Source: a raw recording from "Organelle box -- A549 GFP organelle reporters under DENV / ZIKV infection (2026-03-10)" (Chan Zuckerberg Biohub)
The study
Live A549 human lung adenocarcinoma cells, each well carrying one GFP-tagged organelle marker, were imaged in 3D every 6 h on a spinning-disk confocal in two uninfected wells, a Dengue-virus well and a Zika-virus well. The collection allows the marker and cell shape to be compared with and without virus.

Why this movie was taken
It is one uninfected control field, from well A3, among 31 control fields with this marker (wells A3 and B3); it was not chosen for any event. Left: GFP-tagged ACTB, a marker for the actin cytoskeleton, as a maximum projection that may not span the whole cell depth, gamma 0.7, fixed contrast; the brightest parts can saturate. Right: label-free phase of the same field, one plane, reconstructed from brightfield. Four frames at 0, 6, 12 and 18 h after the first; in the infected wells filming began a few hours after virus was added. 0.353 µm per pixel. Cells can move, divide or detach unseen between frames. No correction for bleaching, drift or focus was added. Fields of one well may overlap and are not independent replicates.

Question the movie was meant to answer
Without virus, how do the ACTB signal, cell shape and number of cells in the field compare across 18 h?

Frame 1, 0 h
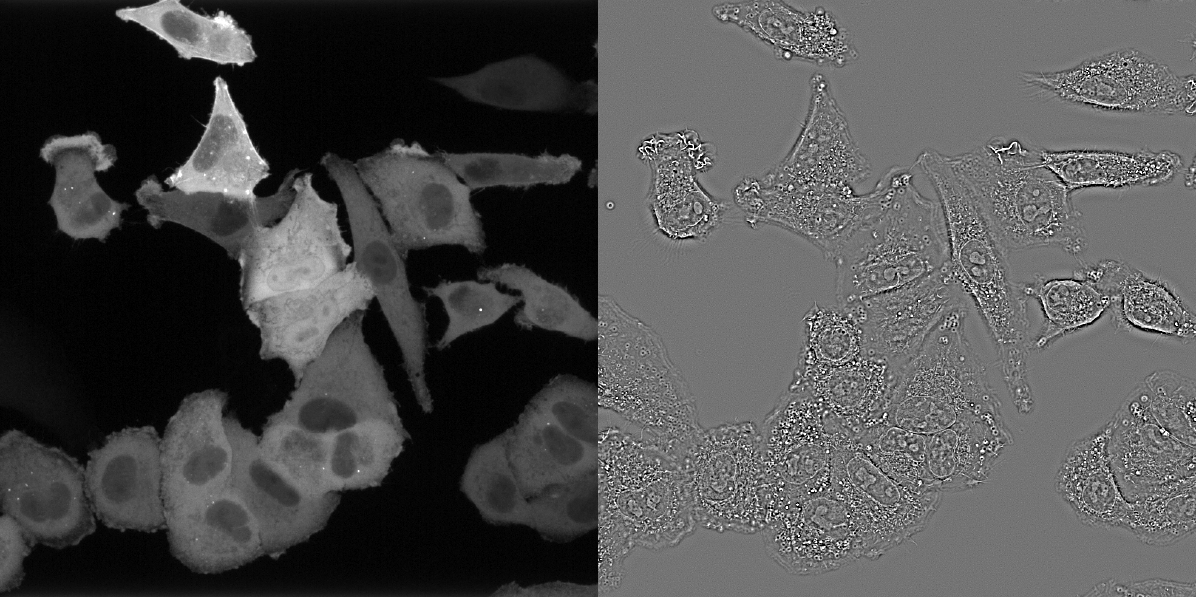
These A549 lung carcinoma cells carry GFP-tagged β-actin, which reports both unpolymerised monomer and filaments. Actin normally cycles between the two: assembly at the membrane pushes out lamellipodia and filopodia, while cortical filaments and myosin hold shape and retract the rear. This virus-free field sets the baseline for how much ACTB signal, shape and cell number drift over 18 h on their own, against which Dengue and Zika effects can be judged.

At the start the culture is subconfluent, with cells adherent and spread and none obviously rounded for mitosis or dying. Cells in the lower island hold together as broad epithelial-like sheets, whereas those above are spindle-shaped or triangular, probably motile. One isolated cell carries a folded, ACTB-rich ruffle at one end, suggesting a polarised leading edge. Elsewhere ACTB is mostly diffuse, consistent with a large monomer pool, with enrichment at some edges, fine protrusions and scattered puncta of unknown nature.

Most nuclei exclude the marker, but two bright neighbouring cells have nuclear signal near the cytoplasmic level, sparing nucleoli; altered actin transport or freed GFP could explain this. Expression varies widely, and several cells seen in phase beside the island have almost no GFP, so fluorescence alone would undercount cells.

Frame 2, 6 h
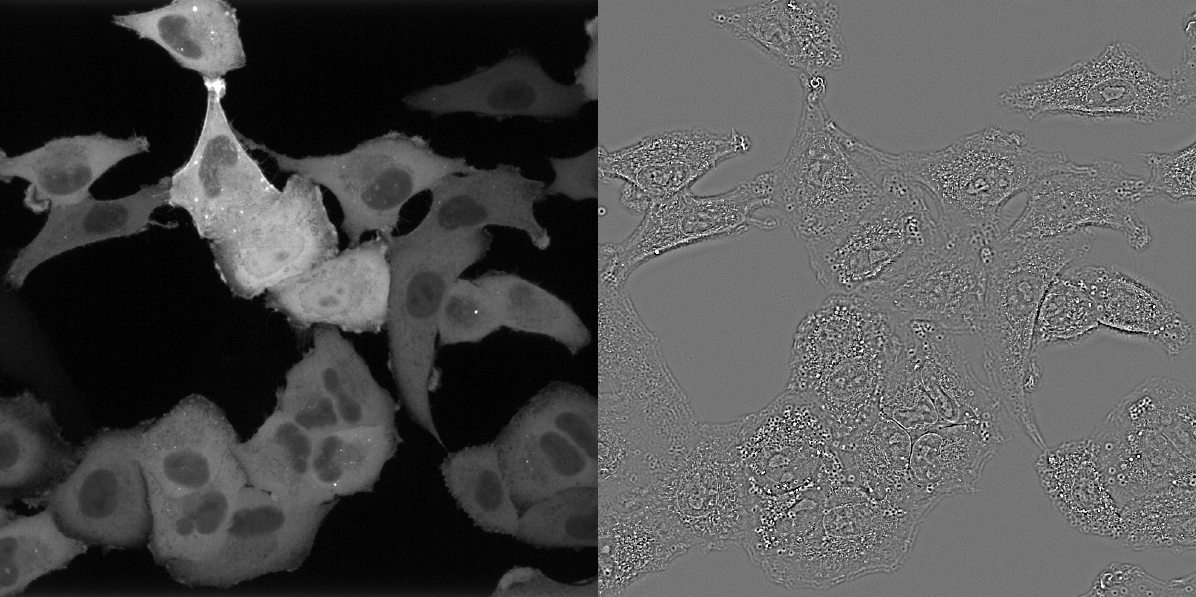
Over six hours the upper cells remodelled and moved, turning separate spindles into a loose network, which supports the earlier guess that they are motile. The triangular cell's tapered tip now meets the cell above it at a compact, ACTB-rich junction about 7 µm wide, probably opposed ruffles or actin gathered at a new contact; bright ACTB along its concave sides fits a cortex under tension. The long spindle cell broadened at its upper end and closed against neighbours. Fine ACTB-positive fibres bordering or crossing the remaining gaps could be filopodia or retraction fibres.

The ruffled cell probably lost its folded front and moved or re-polarised, but identities on that side are uncertain.

The lower island stayed cohesive, and the cell at its tip has probably divided within it. Its single large nucleus (about 205 µm²) is replaced by two smaller, irregular ones (about 120 µm² each), with an ACTB-brighter line between them in GFP and a thin boundary in phase. The daughters have already re-spread, so rounding itself was missed.

The two cells with nuclear ACTB kept it, making it a persistent trait rather than a brief fluctuation. Overall ACTB brightness shows no clear shift. Beyond the probable division cell number changes little, and no rounded mitotic cell is visible.

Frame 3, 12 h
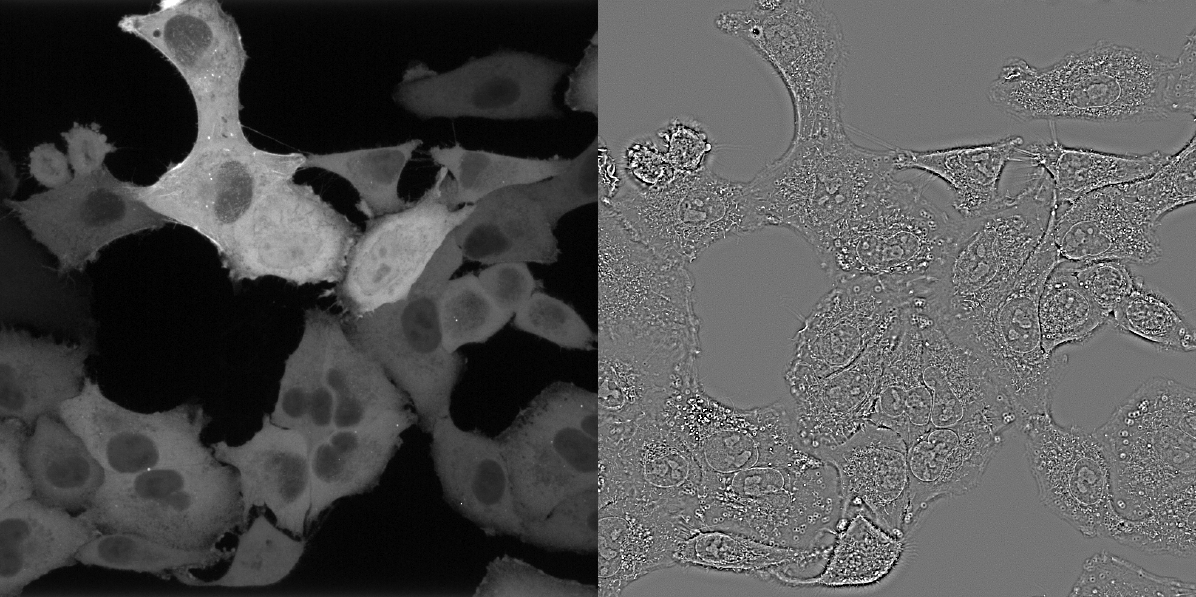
The uninfected population now appears to be growing as well as migrating. Where the upper-left spindle cell lay, two small, rounded, strongly refractile cells sit side by side with ruffled or blebbing edges. They are probably daughters that have not yet re-spread, although a dying cell breaking up could look similar. Three cells replace the small pair right of centre, and two slim cells joined by fine strands lie where one broad cell was. Two more small cells border the lower island; one is compact and refractile, with ACTB almost even across its body, so it is thick or possibly near mitosis. Together these suggest divisions between frames, though migration could supply some of the cells.

The compact ACTB-rich contact has become a broad bridge, about 15 µm across, so that concentration was transient. The triangular cell spread sideways, with fine linear ACTB bundles running into its pulled-out corners, probably stress fibres bearing traction. One cell with nuclear ACTB elongated and moved away from the island's tip, leaving fine fibres nearby; both such cells retain the trait. The typical ACTB level inside ordinary cells is about a tenth below the start, a small decline that spreading, dilution by growth or bleaching could each produce.

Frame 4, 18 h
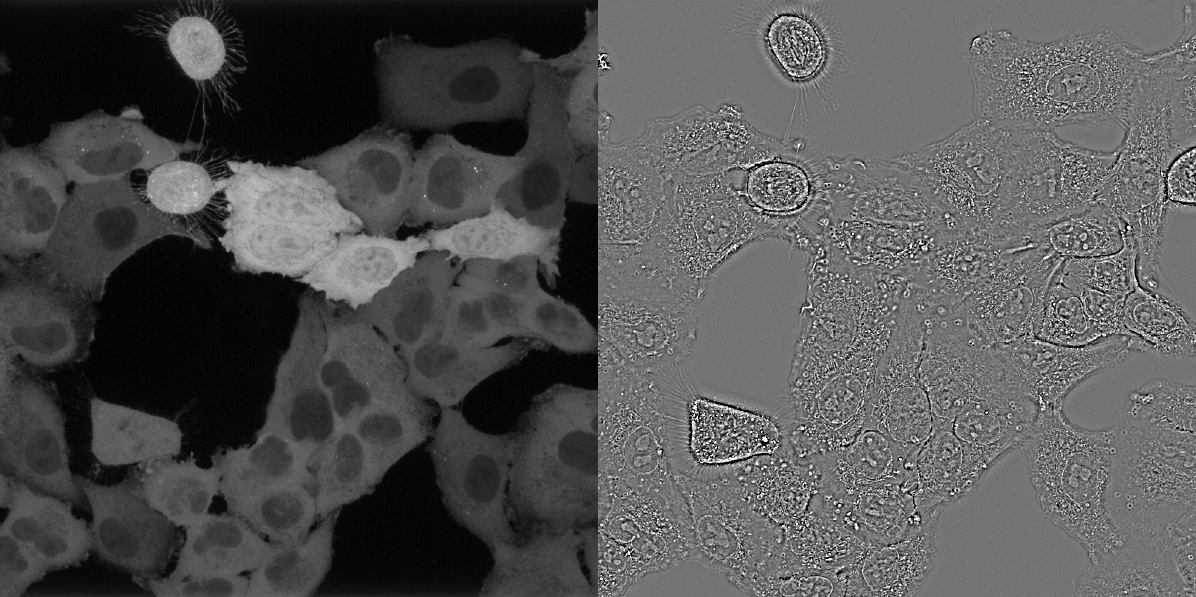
Proliferation now dominates this uninfected field. The two cells with nuclear ACTB have become four similarly bright cells, one pair abutting and the other joined by a narrow strand. Both probably divided, making the trait heritable through at least one division.

The tall upper cell and the triangular cell have lost their bridge and rounded up to about 18 by 23 µm, leaving radial ACTB-positive retraction fibres. They are strongly refractile and show no clear nuclear exclusion of ACTB, so they are probably entering mitosis: cortical actomyosin rounds the cell while fibres keep its old attachments (PMC7423972), and nuclear envelope breakdown lets ACTB mix. In another uninfected field a cell with the same fringe showed a dark metaphase bar, and two spread cells stood there 6 h later. Neither cell here shows such a bar, so the stage is unresolved and detachment or death remains possible; in a thick cell, brighter cytoplasm in the projection can also hide a nucleus.

Spread cells replace the small refractile pair at upper left, favouring re-spreading daughters over death. The slim cells broadened and closed their gaps, while the lower gap persists. A compact, fibre-fringed cell beside it also lacks a clear dark nucleus; it is retracting, rounding for mitosis or newly arrived. Cell number has risen, while the typical ACTB level in ordinary cells is nearly a fifth below the start.

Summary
Actin in these uninfected A549 cells supports spreading, migration, contact and rounding, while β-actin exchanges between monomer and filaments. At 0 h the culture was subconfluent, with a cohesive lower island and more separate, spindle-shaped or triangular cells above. By 6 h the upper cells had moved into a loose network, ACTB concentrated where the triangular cell met its neighbour, and the cell at the island's tip had probably divided. By 12 h that contact had widened into a bridge, fine ACTB bundles ran into stretched corners, and clusters of small cells suggested more divisions. By 18 h cells had filled much of the open space. The two bright cells with nuclear ACTB had become four, and the two formerly bridged cells had apparently rounded up, probably to divide, still anchored and linked by fine ACTB-positive fibres. The refractile pair seen at 12 h had probably re-spread. Identities across the 6 h intervals are inferred, and no division was caught directly.

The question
The movie answers this partly. ACTB stays mostly diffuse with dark nuclei, but its typical level inside ordinary cells falls by about 18% from 0 to 18 h; three other uninfected fields fall by about 7 to 17%. Individual cells vary in both directions, and spreading, dilution by growth and uncorrected bleaching cannot be separated, so an infected field must exceed this decline. Shape changes more: elongated cells give way to broader, contacting cells (6 and 12 h), cells cover about 54% of the field at first and 77% at the end, and rounded, fibre-fringed cells appear at 18 h. GFP-visible cells rise by eye count from about 26 to about 40, through probable division plus an unknown amount of migration across the field edge; cells almost without GFP add a few more. Rounding, retraction fibres and bright compact cells thus occur without virus, in other control fields too, and cannot alone indicate infection. A few fields do not define the full control range.

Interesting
1. Nuclear ACTB seems inherited: two cells show it from 0 to 12 h and four similar cells at 18 h. Nuclear and cytoplasmic levels are about equal, whereas two equally bright neighbours hold roughly half in the nucleus at 0 h, so high expression alone is an unlikely cause. Altered transport (importin-9 brings actin in, exportin-6 takes it out; PMC9437273) or free GFP fit better. I am fairly confident of the persistence, moderately of the inheritance. Frequent imaging with a DNA dye would trace the lineage; sorting these cells for a GFP blot would detect cleavage.

2. Two cells bridged at 12 h are both rounded at 18 h. They could be sisters cycling in near synchrony, which their matching brightness allows, or this could be chance or a shared detachment. Confidence is low. Lineage tracking and phospho-histone H3 staining would separate these.

3. Several island cells seem to hold lobed or closely clustered nuclei, clearest at 6 and 12 h. The pair at the island's tip replaced one nucleus and has a boundary between them, so it is probably two daughter cells, each with an irregular nucleus. Elsewhere failed cytokinesis, nuclear deformation or overlapping cells remain possible. Confidence is moderate for the shapes, low for the cause. Membrane, lamin and DNA labels in 3D would show how many nuclei each cell contains.

